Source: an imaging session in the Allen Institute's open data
# A motor cortex neuron that earned water, then fired on after the drink

For fourteen minutes, one neuron in a mouse's motor cortex controlled a water spout. Its activity pulled the spout toward the mouth. Yet on a quarter of the rewards the neuron fired strongly after the water had arrived, when firing could only delay the next trial. Late in the session, when the task had become harder, it produced a run of well-timed bursts that won ten trials in a row. The mouse still got water no more often than at the start, because the neuron usually dipped for the drink and then burst again.

The surrounding cells help explain this. About half of the recorded neurons dipped during drinking, and eight rose as the licking stopped. The chosen neuron fired after water on the very first trial. The task seems to have been laid over a routine that the circuit already had, perhaps from earlier training.

## The circuit and the task

The upper layers of primary motor cortex hold excitatory neurons that combine sensory and thalamic input, excite one another, and drive the deeper cells that carry commands out of the cortex. A brain-computer interface tests how flexible this network is by making reward depend on a single cell, the conditioned neuron. In published work with this task, mice raised that neuron's activity about 2.2-fold within 40 trials while most neighbours changed little (Daie and colleagues, 2026, bioRxiv preprint).

Here, 19 neurons were imaged 125 micrometres deep, in upper layer 2/3, about 19 times a second. The mouse was a five-month-old female whose excitatory cells made the calcium indicator jGCaMP8s. Activity is given as the percentage by which a cell's fluorescence exceeded its resting level. A "burst" of the conditioned neuron means at least 100% above rest, a doubling.

Each trial began with the spout withdrawing and a sound. Whenever the conditioned neuron was brighter than a threshold, the spout stepped closer, and the brighter the cell, the faster it came. If it travelled 6 millimetres within 10 seconds, a lick released water. After a reward, the next trial could not start until the neuron had dropped back below threshold.

The mouse collected water on 53 of 73 trials. Its training history is unknown, but it knew the routine, typically licking 0.13 seconds after the spout's arrival. Three trials in which the microscope lost track of the cells are left out of the neural measurements, leaving 51 rewards.

## Early rewards did not need bursts

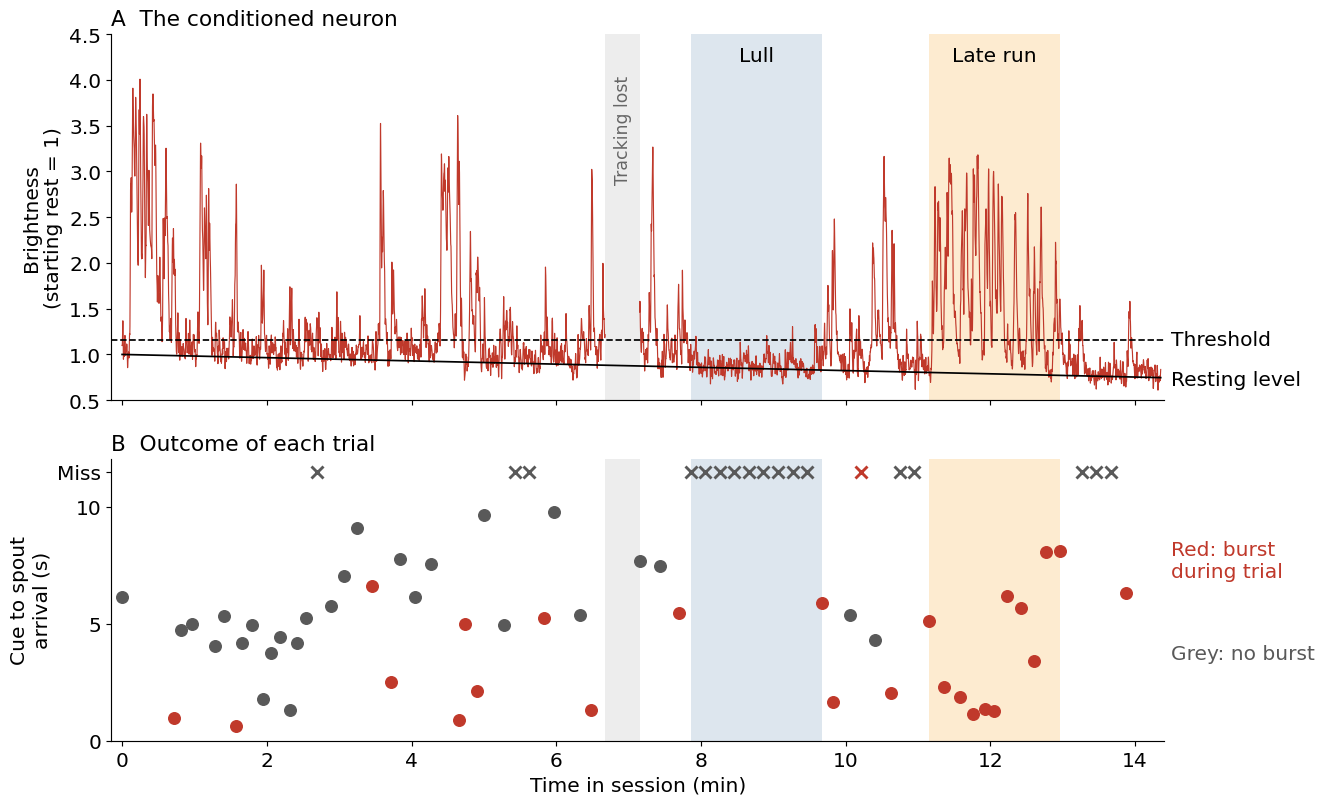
At first the conditioned neuron had little to do. The threshold lay only about 16% above its resting brightness, and frame-to-frame noise was about 20%. Noise and weak activity were enough to nudge the spout home in about five seconds. Of the 51 rewards, 27 came on trials without a burst.

The cell's resting brightness then faded, by about a quarter over the session, while the threshold stayed put. By the end the threshold lay about 56% above rest. Through trial 41, the spout arrived on 25 of 28 trials without a burst. Afterwards it arrived on only 2 of 16. Trials with a burst succeeded throughout, 25 times out of 26.

Two stretches show the change. The neuron gave no burst during trials 8 to 19, and the mouse won 11 of the 12. It gave none during trials 42 to 50, and the mouse lost all nine. This second stretch, the lull, lasted 108 seconds. About half of the difference in brightness between the two came from the lower resting level, and half from a loss of weak activity.

Bleaching, a drift of focus or fading background activity could each cause the dimming, which was near 14% in the typical cell. Whatever the cause, falling success here does not mean that the circuit forgot anything. Reward went from nearly free to almost wholly dependent on bursts, so a strong reason to learn appeared only in the second half.

## The conditioned neuron sometimes burst after the water

The neuron spent 124 seconds bursting, 15% of the session. Only 18% of that bursting fell in the periods when it could move the spout, and 77% fell between the water and the next cue. The rules alone can produce this imbalance, since a burst quickly ends a trial and then prolongs the wait after it. The same activity, played backwards through the same rules, puts 78% of its bursting after the water.

Better evidence comes from a fixed window. Between 1.5 and 3.5 seconds after the water, the neuron averaged burst level on 13 of 51 rewards. It did so on 5 of the 30 rewards with no burst in the preceding three seconds, or 17%, against 6% of similarly quiet moments across the session.

The very first reward, won without a burst, was followed by 22 seconds of almost unbroken bursting. The next cue came 37 seconds after the water, against a minimum of 3.5. That episode and two like it, on trials 4 and 24, supplied nearly nine tenths of the bursting in the first 24 trials. Across the session, waiting for this one cell and its slowly fading calcium signal to settle cost the mouse 126 seconds.

The neuron was therefore capable of strong firing from the outset, but most rewards did not set it off. A plausible guess is that one of its inputs concerns something the mouse sometimes does when it stops licking, such as shifting its posture or moving its paws.

## A late run restored the rewards but lengthened the waits

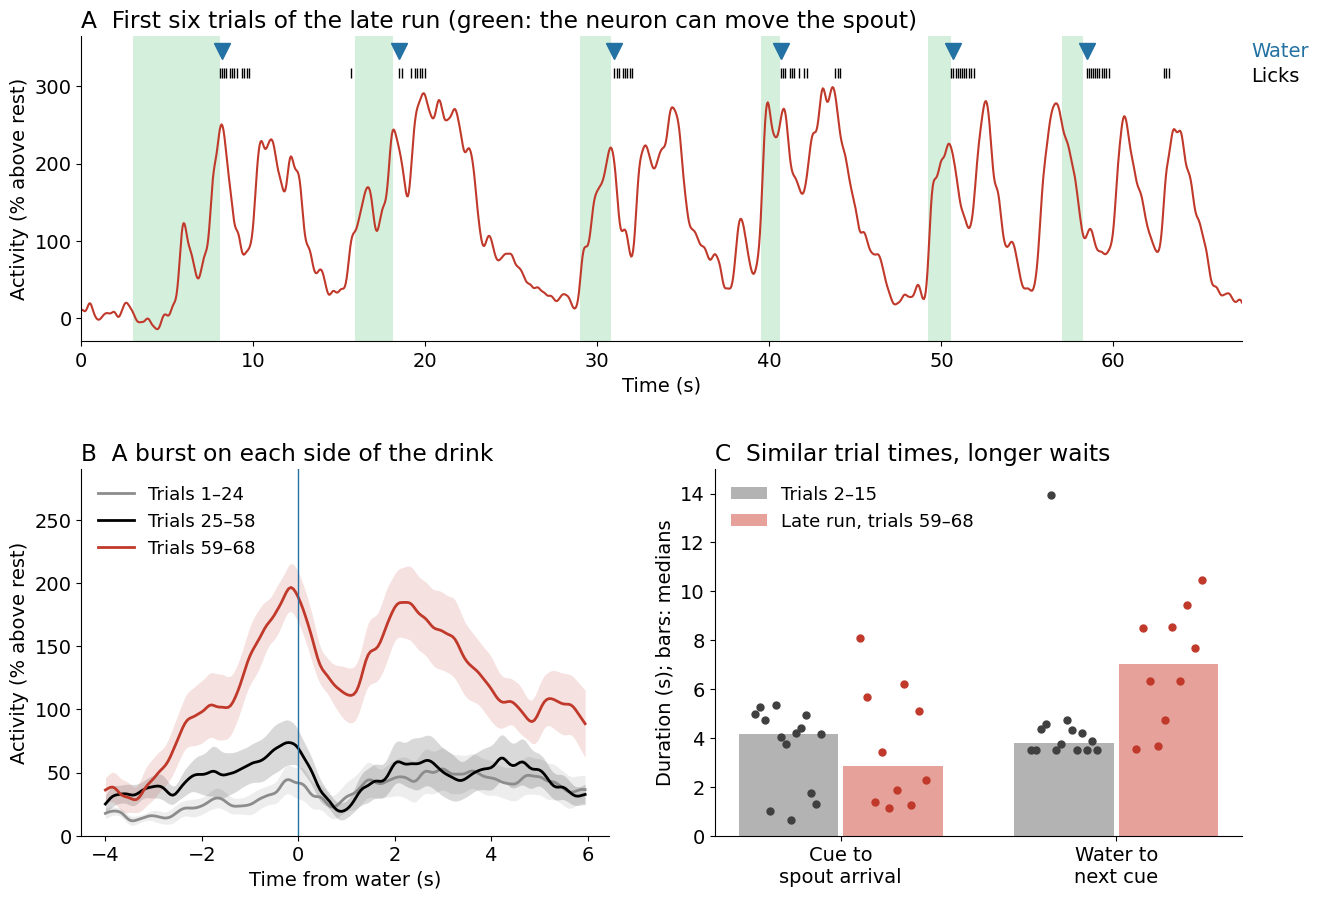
About 90 seconds after the lull, the neuron changed. On ten consecutive trials, 59 to 68, it burst in time to bring in the spout. It was bursting for 31% of its time in control, against 3% before. In the first second after the cue it averaged 112% above rest, against 33% in the first 24 trials, although it was already at 60% just before the cue.

The after-drink firing grew too. It followed 7 of these 10 rewards, against 6 of the other 41. The average response had two nearly equal humps: 187% above rest just before the water, 121% during drinking, and 179% about two seconds after the water. The published study describes raised activity after reward as a lingering of the earlier burst, and found that it lengthened the waits between trials. In this neuron the signal fell and climbed again, which requires new firing.

The bursts made up for the harder threshold, but did not reliably beat the easy early trials. The spout arrived in a median of 2.9 seconds, compared with 4.2 seconds on trials 2 to 15, and the mean was 3.6 seconds in both. Meanwhile the second hump was costly. The median wait from water to the next cue grew from 3.8 to 7.0 seconds. The run yielded 5.5 rewards a minute. That was a real recovery from the lull, but below the 7.1 of trials 2 to 15, and level with the start only if the long first trial is counted.

The increase was confined to a few cells. Relative to each cell's usual variability, the conditioned neuron rose most of all 19, as expected in a stretch picked out by its bursts. Four others rose clearly, and the median cell did not change. One of the four rose just as much in absolute terms, although it had no control over the spout.

Was this learning? It came after bursts had become necessary. But it did not last. The neuron burst for under 1% of the final 84 seconds, and three of the last five trials timed out. Its activity just after the cue showed no steady trend over the session (rank correlation with trial number, 0.04). The evidence supports a two-minute state in which the cell was easily driven, both before and after the drink. The mouse may have found an action that recruits it and then let the action go. Nothing here demonstrates a lasting change in synapses.

## Activity peaked at the first lick, then dipped

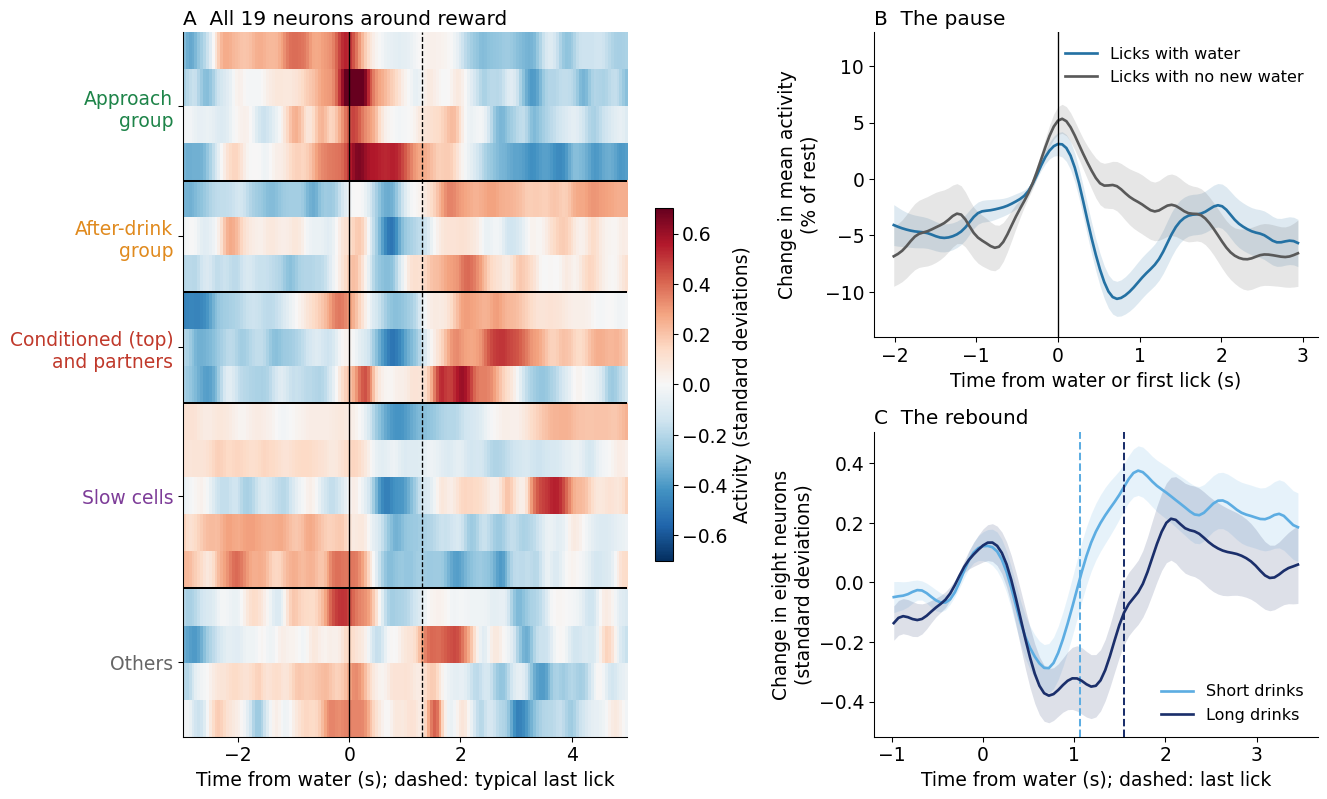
The cue had a modest effect, raising at least 5 of the 19 neurons, by 7 to 17 percentage points. No cell responded detectably when a trial silently timed out. Around reward, activity rose and then fell. Nine neurons rose as the spout arrived and the first lick landed. Then, between the moment before the water and about 0.8 seconds after it, 10 of the 19 fell by more than randomly shifted reward times would allow, and none rose. The population mean dropped from 34% to 24% above rest, reached its low at 0.7 seconds, and fell on 43 of 51 rewards.

More than half of this fall is the end of the preceding peak. Measured against activity one to three seconds before the water, four cells were reliably lower and one was higher. The dip was not simply the aftermath of a winning burst, because it also occurred on trials without one, at 8 points.

Brain movement is an unlikely full explanation. The average sideways shift around reward was under a micrometre, although it was measured only about once a second. The cells with the largest dips also fell steeply when they had been active and barely dimmed when they had been quiet, which suggests a pause in firing.

Licking alone did not reproduce the pause. In 22 bouts of licking that brought no new water, the population fell by only 1 point, against 10 with water. These bouts were shorter, however, and eight came from the long wait after the first reward. On six trials the mouse took more than a second to collect, which separates the spout's arrival from the water. The ten dipping cells fell by only 1 point after the arrival. They fell after the water on all six trials, by 13 points on average. Six trials are few, but they tie the pause to drinking.

In other work, reward recruits inhibitory neurons in motor cortex, including the parvalbumin cells that can strongly suppress excitatory firing (Lee and colleagues, 2022, eLife). Such inhibition could produce this pause. So could a loss of excitation as the body goes still to drink. No inhibitory cells were recorded here.

## The rebound waited for the last lick

A drink typically ended 1.3 seconds after the water came. Eight of the 19 neurons then rose. Five, the conditioned neuron among them, overshot their level of a few seconds before the water, while three merely recovered. Their steepest climb came about 0.1 seconds after the last lick.

Drinks varied in length, which separates a fixed delay after reward from a response to stopping. After the shorter half of drinks, ending at about 1.1 seconds, the steepest climb came at 1.0 seconds. After the longer half, ending at about 1.5 seconds, it came at 1.4 seconds. The rise was sharper when timed from each trial's own last lick than from another trial's (p < 0.001). Single trials were noisy, with a correlation of only 0.31 between the two times. The ends of unrewarded bouts produced no reliable rise in any cell.

These neurons thus mark the passage out of drinking, a moment at which the published study also saw population activity change. A fixed recovery from inhibition would not stretch with the drink. More probably, whatever holds the cells down lasts as long as the drinking does, or they are driven by the next movement. Either could also set the timing of the conditioned neuron's second burst.

## Small groups acted together with or without reward

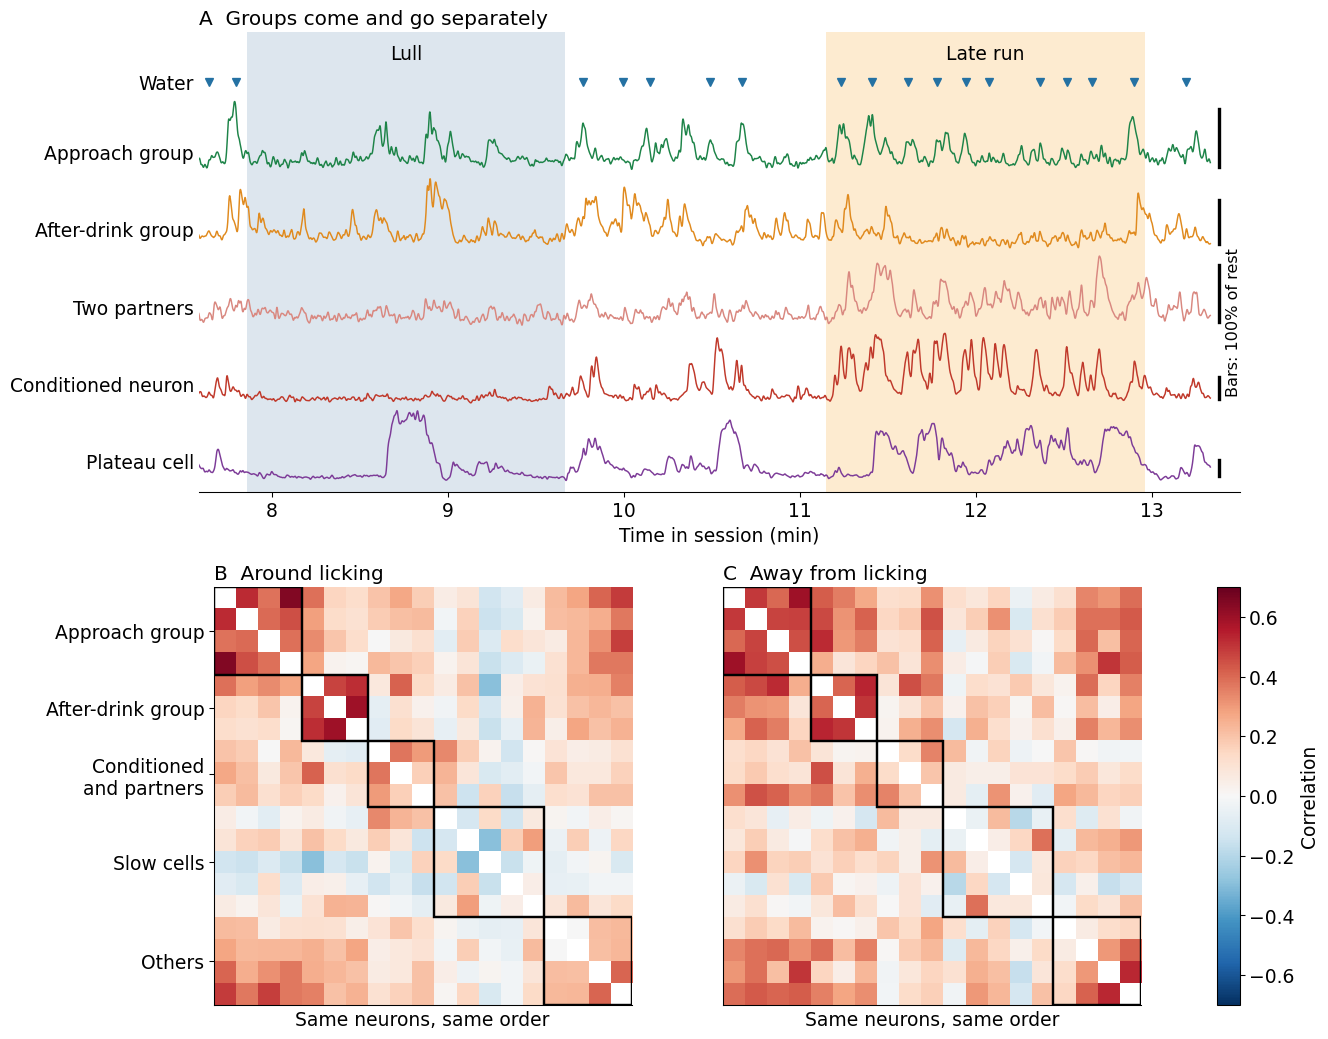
The average pair of neurons was weakly correlated, at 0.14, but some cells formed tighter groups. Four neurons, the approach group, peaked as the spout arrived and correlated with one another at 0.48. Three others, the after-drink group, peaked two seconds later and correlated at 0.51. Between the groups the correlation was 0.24. The conditioned neuron stood apart from both, at 0.19 and 0.00. It had two looser partners of its own, at 0.37 and 0.39, both of which rose after drinking. The rebound therefore draws on at least two sets of cells that are only loosely linked.

The names describe average timing and should not be taken as functions. The approach group climbed by 25 points before rewards won with a burst, but by only 2 before the others, although the spout came just as close. Because the easy rewards came early, this difference could also reflect time in the session. The group fell by 24 points after the spout's arrival on the six slowly collected trials, and rose by 14 at the start of unrewarded licking. It may follow the mouse's own movements more than the spout's distance.

The groups did not need reward to hold together. In the 376 seconds well away from any recorded lick, both had internal correlations of 0.48. The pattern across all 171 pairs resembled the pattern around licking, with a similarity of 0.73, where shuffled cells rarely exceeded 0.22. Removing shared background glow left the after-drink group near 0.45 and the approach group at 0.34 to 0.46, depending on how the glow was estimated. Indeed, the timing of cues, licks and rewards predicted essentially none of the typical cell's moment-to-moment variance in held-out stretches, whereas the other cells predicted 22%.

The lull shows that these sets of cells can be engaged separately. With no water for almost two minutes, the approach group still produced four large events and the after-drink group six. The conditioned neuron's silence is what made the lull, but its partners also produced none, against about three a minute at other times. The cortex had not gone silent, but the part that paid had. The two active groups also became more alike, correlating at 0.49, and their largest events coincided with a small shift of the brain, so the mouse may have been moving.

Photostimulation experiments in this area found stronger influence between neurons with similar responses to reward (Daie and colleagues, 2026). Local connections of that kind could bind these groups. Shared input related to different movements would do so equally well.

## Slow cells held their activity for many seconds

Five other neurons ran on a slower clock. Their fluctuations persisted for 4 to 15 seconds, compared with 1.5 to 3 seconds in the two main groups, a difference seen mostly in the second half of the session. They were essentially uncorrelated with those groups and, on average, with one another (0.02 in both cases). No single slow signal, such as arousal, seems to have driven them together. Yet all five dipped at reward.

The most striking was the cell that matched the conditioned neuron's late increase. It produced nine plateaus that stayed more than 150% above rest for over five seconds, all in the second half. The longest lasted 16 seconds and reached five times resting brightness. It came in the middle of the lull, while the conditioned neuron was silent, so neither reward nor successful control was needed to start it.

Reward could interrupt this activity. On 14 occasions the cell was high as the water arrived. It fell on 13 of them, on average from 166% to 86% above rest in about a second. From the same level at moments without licking, it slipped only to 154%. A signal that can fall so quickly is not merely a sluggish indicator, so the plateaus probably reflect sustained firing. Steady input tied to a held posture is one guess at their source. Their growth in the second half deserves caution, because the image shifted by a few micrometres around mid-session.

## What this session adds

In this one mouse, a patch of upper motor cortex passed through a loose sequence around each reward. One group peaked as the spout arrived, many cells dipped during the drink, and some rose when the tongue stopped. The conditioned neuron's brief period of good control kept that shape and enlarged it on both sides of the drink. One guess is that the quickest way to drive a chosen neuron is to turn up an input it already has, together with that input's unwanted timing.

The main unknown is the body. Only tongue contacts with the spout were available, with no record of paws, whiskers or pupil. Mice are known to move between engaged and disengaged states lasting minutes, which pupil size and movement predict (Hulsey and colleagues, 2024, Cell Reports), and the lull and the late run could be such states. The 19 cells were also picked by hand, so the fractions given here describe these neurons and not the whole layer.

